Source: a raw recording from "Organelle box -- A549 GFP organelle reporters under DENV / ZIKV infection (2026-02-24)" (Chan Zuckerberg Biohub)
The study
Live human lung adenocarcinoma cells (A549), each well carrying one GFP-tagged organelle marker, were imaged in 3D every 6 h on a spinning-disk confocal: two uninfected wells, one given dengue virus and one given Zika virus.

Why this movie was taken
It is one of nine fields from the Zika well (D2) with this marker, part of a systematic collection for comparing organelles and cell shape across conditions; it was not chosen for any event. Left: GFP-TOMM70, marking the mitochondrial outer membrane, as a maximum projection that may not span the whole cell depth (gamma 0.7, fixed contrast; the brightest parts can saturate). Right: label-free phase of the same field, one plane, reconstructed from brightfield. Four frames, at 0, 6, 12 and 18 h after the first; filming began a few hours after virus was added, exact delay and dose not given. Scale 0.352 µm per pixel. No channel shows which cells are infected. Cells can move, divide or detach unseen between frames; bleaching, drift and focus are uncorrected. Fields of one well may overlap and are not independent replicates.

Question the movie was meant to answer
Do the mitochondrial network (shape, distribution, brightness) and the cells' number, shape and arrangement change over 18 h in a Zika-exposed well, and if so, how?

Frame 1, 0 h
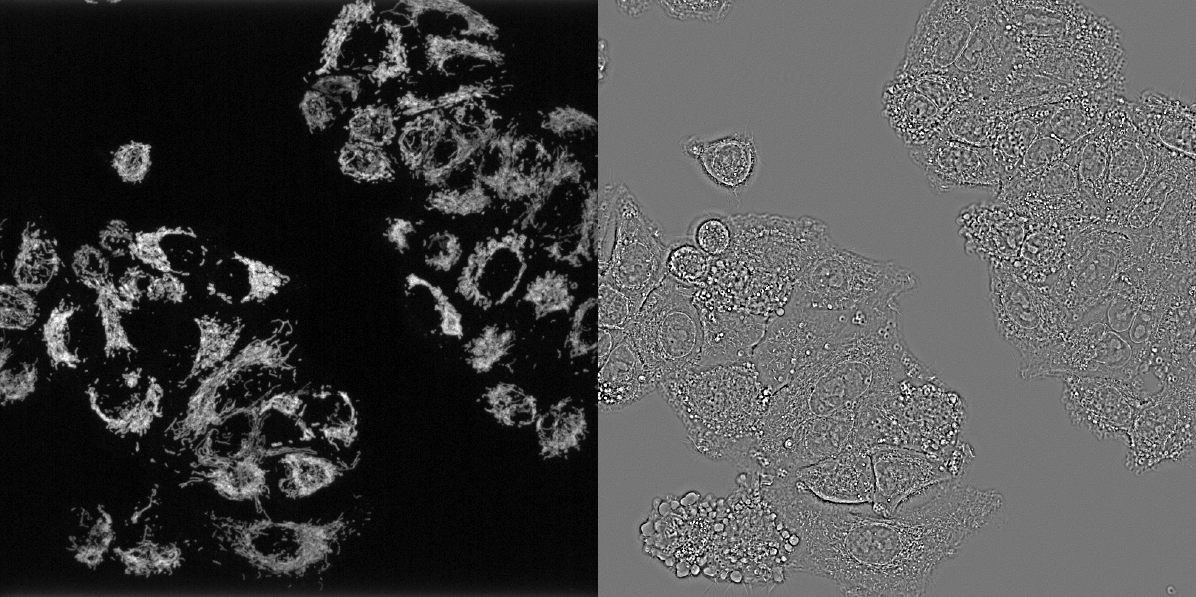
These A549 cells are lung epithelial cells that spread as cohesive islands, each powered by a mitochondrial network that motors distribute along microtubules and that fusion and fission continually remodel. GFP-TOMM70 sits in the outer membrane, where TOMM70 helps receive newly made proteins for import; it also supports MAVS antiviral signalling (PMC7583919). It therefore reports mitochondrial shape and position, not membrane potential. Zika virus replicates on ER membranes, which contact mitochondria, and in other cell types it shortens and rounds mitochondria (PMC7785723, PMC10539660) and can cause massive ER-derived vacuolation (PMC6971992). The experiment asks whether such changes emerge over 18 h.

Hours into exposure, the population is mostly attached and spread in two islands with open substrate 24–44 µm wide between them, plus one isolated cell. Mitochondrial states already differ between neighbours: some cells keep long, aligned filaments reaching toward their edges, while others pack short rods into dense crescents beside the nucleus. Several cells are granular, two compact round cells with dim TOMM70 touch on one island and may be recent daughters, and one region at an island's edge is crowded with large blebs, its mitochondria confined to sparse clumps. Uninfected wells hold blebbed, granular and crescent-bearing cells too, so none of these states marks infection; the blebbing is more likely a surface state of incompletely spread cells than a sign of viral death. This frame is a mixed starting point, not an uninfected baseline.

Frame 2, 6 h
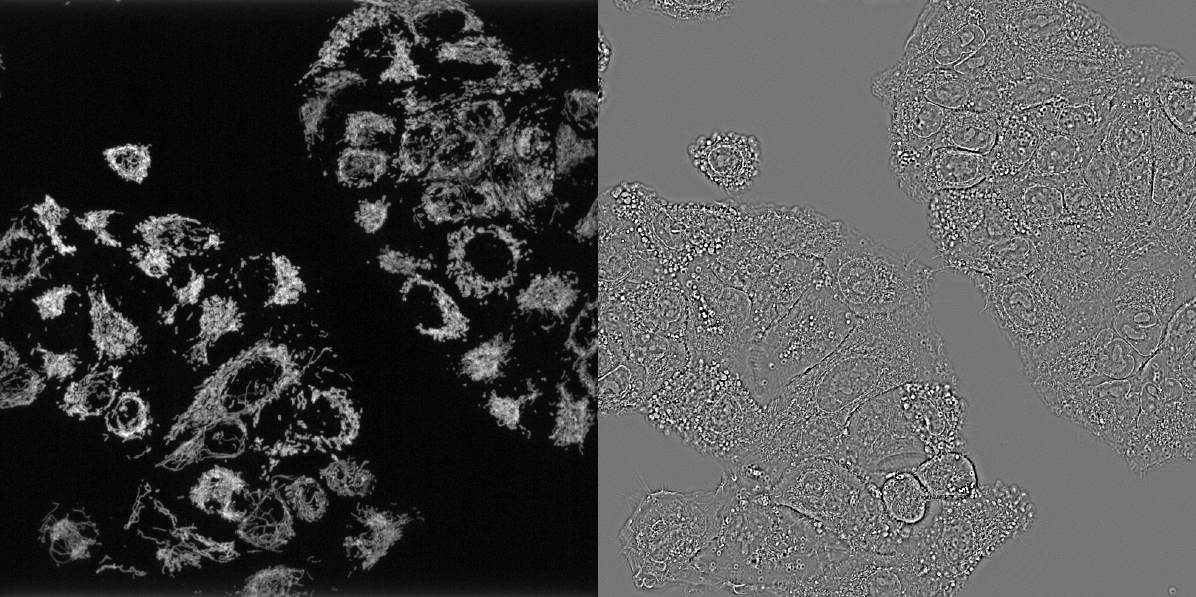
The islands keep spreading and have made first contact, with no uniform collapse or fragmentation of the mitochondrial network. Their facing edges have advanced to within about 5 µm along the upper gap, and a slender bridge of cytoplasm flanked by fine protrusions already links the two fronts, while a gap of roughly 14–43 µm stays open below it. Flat cells now occupy the heavily blebbed region, where long, sparse mitochondrial filaments have replaced the clumps. Blebbing was therefore probably reversible there, although neighbours filling space left by lost cells remains possible. The isolated cell has gone the other way and is now ringed with blebs.

Two rounded cells now touch at the lower part of that island, each with an intact, threadlike network and dimmer TOMM70 than most neighbours. They are probably recent daughters, since A549 cells round up to divide, though division itself fell between frames. The round pair seen earlier is gone, by respreading or detachment.

The long-filament cell keeps its network, now wrapped around the nucleus. Its granular neighbour still holds the mitochondrial arc it had at 0 h, with scattered shorter rods beside it. Viral ER remodelling could displace mitochondria, but this arc is not new and similar arcs are common in uninfected wells.

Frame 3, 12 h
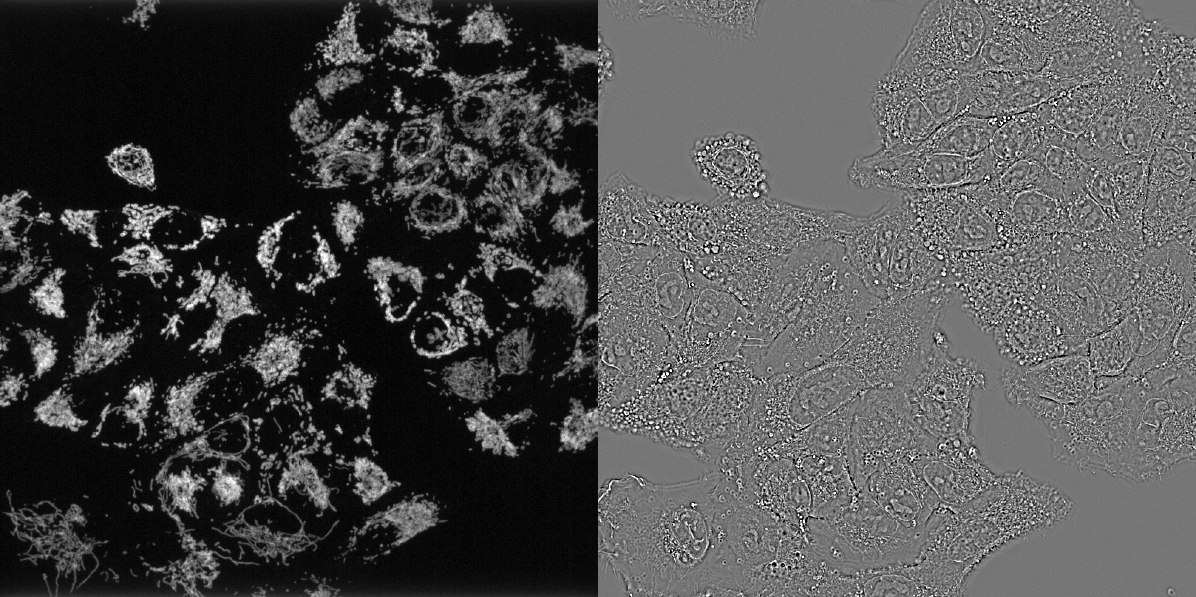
The first narrow contact between the islands has broadened into a continuous sheet across the upper gap, as edge cells crawled in from both sides and two cells now occupy the junction. Open substrate persists below the junction and in the bay above it, where the isolated cell, still compact and ringed with blebs, is all but touching the advancing edge. Cells now cover about 78% of the field, against 70% six hours earlier, with no wave of rounding or detachment. The touching round pair is gone and flat cells fill its place, which supports recent daughters respreading, although their identities cannot be traced across 6 h. A new touching pair with matching dim, fine filaments has appeared low in the other island, probably further daughters.

Mitochondria have shifted unevenly toward shorter forms. Pieces under 4 µm make up a share of the mitochondrial area about 40% larger than at 0 h. Where the long-filament cell lay, a cell now holds short rods massed beside its nucleus, while its thin-filament neighbour apparently keeps its threads. Near the junction, several cells carry stubby mitochondria in crescents or rings around the nucleus, yet the large, well-spread cell at the lower edge has long, branching filaments. Fission outpacing fusion probably explains the shortening. Zika could promote it; crowding alone is less likely, since uninfected fields that grew as dense over the series show little change, but stress, the cell cycle or a difference between wells could also act, and infection is not reported here.

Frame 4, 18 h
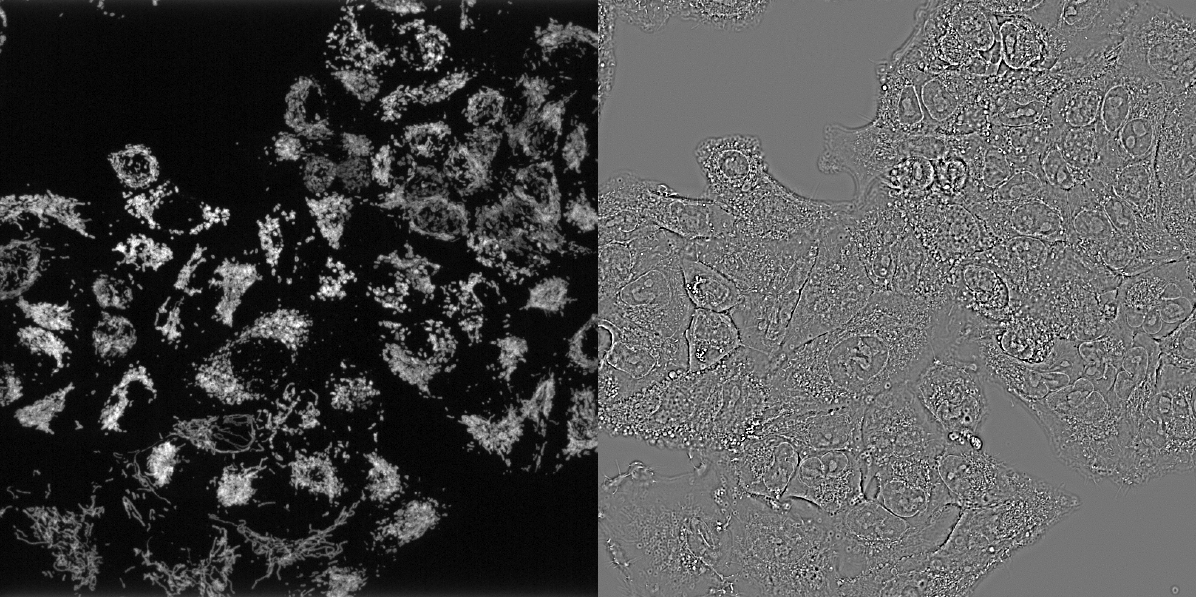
The sheet keeps closing up, now covering about 81% of the field, and mitochondria continue to shorten in many cells without a field-wide collapse. The advancing upper edge has reached the isolated cell and spread up against it, so the cell has joined the sheet; it remains compact, its blebs are less prominent, and its mitochondria still ring the nucleus as before. Its blebbed state was therefore not terminal over this series. The lower gap is still open, narrowing at its mouth from 18–25 to 11–21 µm as thin lamellae cover its upper end. Two compact touching pairs have appeared, one within each former island, which suggests recent daughters, though no division was caught.

Mitochondria diverge between neighbours. The thin-filament cell still wraps threads around its nucleus, lower-edge cells keep long filaments, and the cell beside it, granular at 12 h, now holds longer, curved tubules. Elsewhere the trend runs the other way: cells at the upper edge, the junction and the top of the other island carry rounder, chunkier bodies, probably through fission or swelling, and a large central cell, probably the former long-filament cell by its place and large nucleus, holds granules in an arc around that nucleus. Pieces under 4 µm now make up a share 50–70% above 0 h, with a rise in nearly every part of the field, so the shortening has progressed overall despite local exceptions. Two other fields of this Zika well rise less, and three uninfected fields stay nearly flat. Zika-driven fission, seen in other cell types (PMC10539660), would fit, but infection is not reported and a difference between wells could do the same.

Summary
A549 cells crawl, adhere and divide as cohesive sheets, while microtubule transport, fission and fusion reshape each cell's mitochondria. At 0 h two islands faced each other across 24–44 µm of open substrate, and neighbouring cells already ranged from long filaments to granular crescents; one region was heavily blebbed. By 6 h a slender bridge had linked the islands, and flat cells occupied the blebbed region. By 12 h the contact had broadened across the upper gap, and more cells carried shorter mitochondria massed beside or around the nucleus, although one large lower-edge cell kept long branching filaments. By 18 h the advancing edge had reached the isolated blebbed cell, which joined the sheet while staying compact. Short, chunky mitochondria had become more common still, while long filaments persisted in a minority of cells, mainly at the lower edge. Compact touching pairs at every time point suggest continuing division, though none was caught. The sheet remained attached throughout; unseen loss of individual cells remains possible.

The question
Partly yes. Cell arrangement clearly changes: the islands touch by 6 h and merge by 12 h, and cells cover 62, 70, 78 and 81% of the field at successive frames. Uninfected fields close in the same way, so this is ordinary A549 spreading and growth. In other work, Zika-infected A549 cells begin to round at about 24 h at a high dose (PMC9431523), so an intact sheet here does not argue against infection. Cell number probably rises, but cells were not counted. Mitochondrial shape shifts progressively though unevenly: pieces under 4 µm make up a share of mitochondrial area about 40% above the start at 12 h and 50–70% above it at 18 h. Two other fields of this well rise by about 30% and 20%, while three uninfected fields, from two wells and as dense or denser by the end, change by about 12% or less over 18 h. That association fits Zika-induced shortening seen in other cell types (PMC7785723, PMC10539660), but with one Zika well and no infection marker it cannot separate virus from well. TOMM70 brightness over the cell-covered area stays within about 4%, with almost no saturation, so no loss of signal is evident.

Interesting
1. Blebbing may be reversible. The heavily blebbed region at 0 h holds flat cells with threadlike mitochondria at 6 h, and the isolated cell, blebbed at 6–12 h, is still intact at 18 h and less blebbed. Similar blebbed cells occur in uninfected wells, which argues for a surface state of incompletely spread cells rather than viral vacuolation. Moderately sure, since identity rests on position. Test with minute-scale imaging, a death dye and later Zika envelope staining.

2. One cell appears to switch from long filaments to granules. At the place of the long-filament cell of 0–6 h, a cell with a similarly large nucleus holds short rods at 12 h and granules at 18 h, while its thin-filament neighbour keeps its threads. If infection is uneven, such neighbours could be infected and spared cells; differences in cell cycle or stress would look the same. Low confidence. Test by staining this field for viral protein and comparing mitochondrial length between positive and negative cells.

3. Most touching pairs are dim in both cells. The round pairs at 0 and 6 h, a pair at 12 h and the upper pair at 18 h all show less TOMM70 signal than most neighbours. Sisters sharing one parent's reporter could match, but rounding beyond the projected depth may explain the dimness. Low to moderate confidence. Test by tracking divisions and measuring full-volume signal.

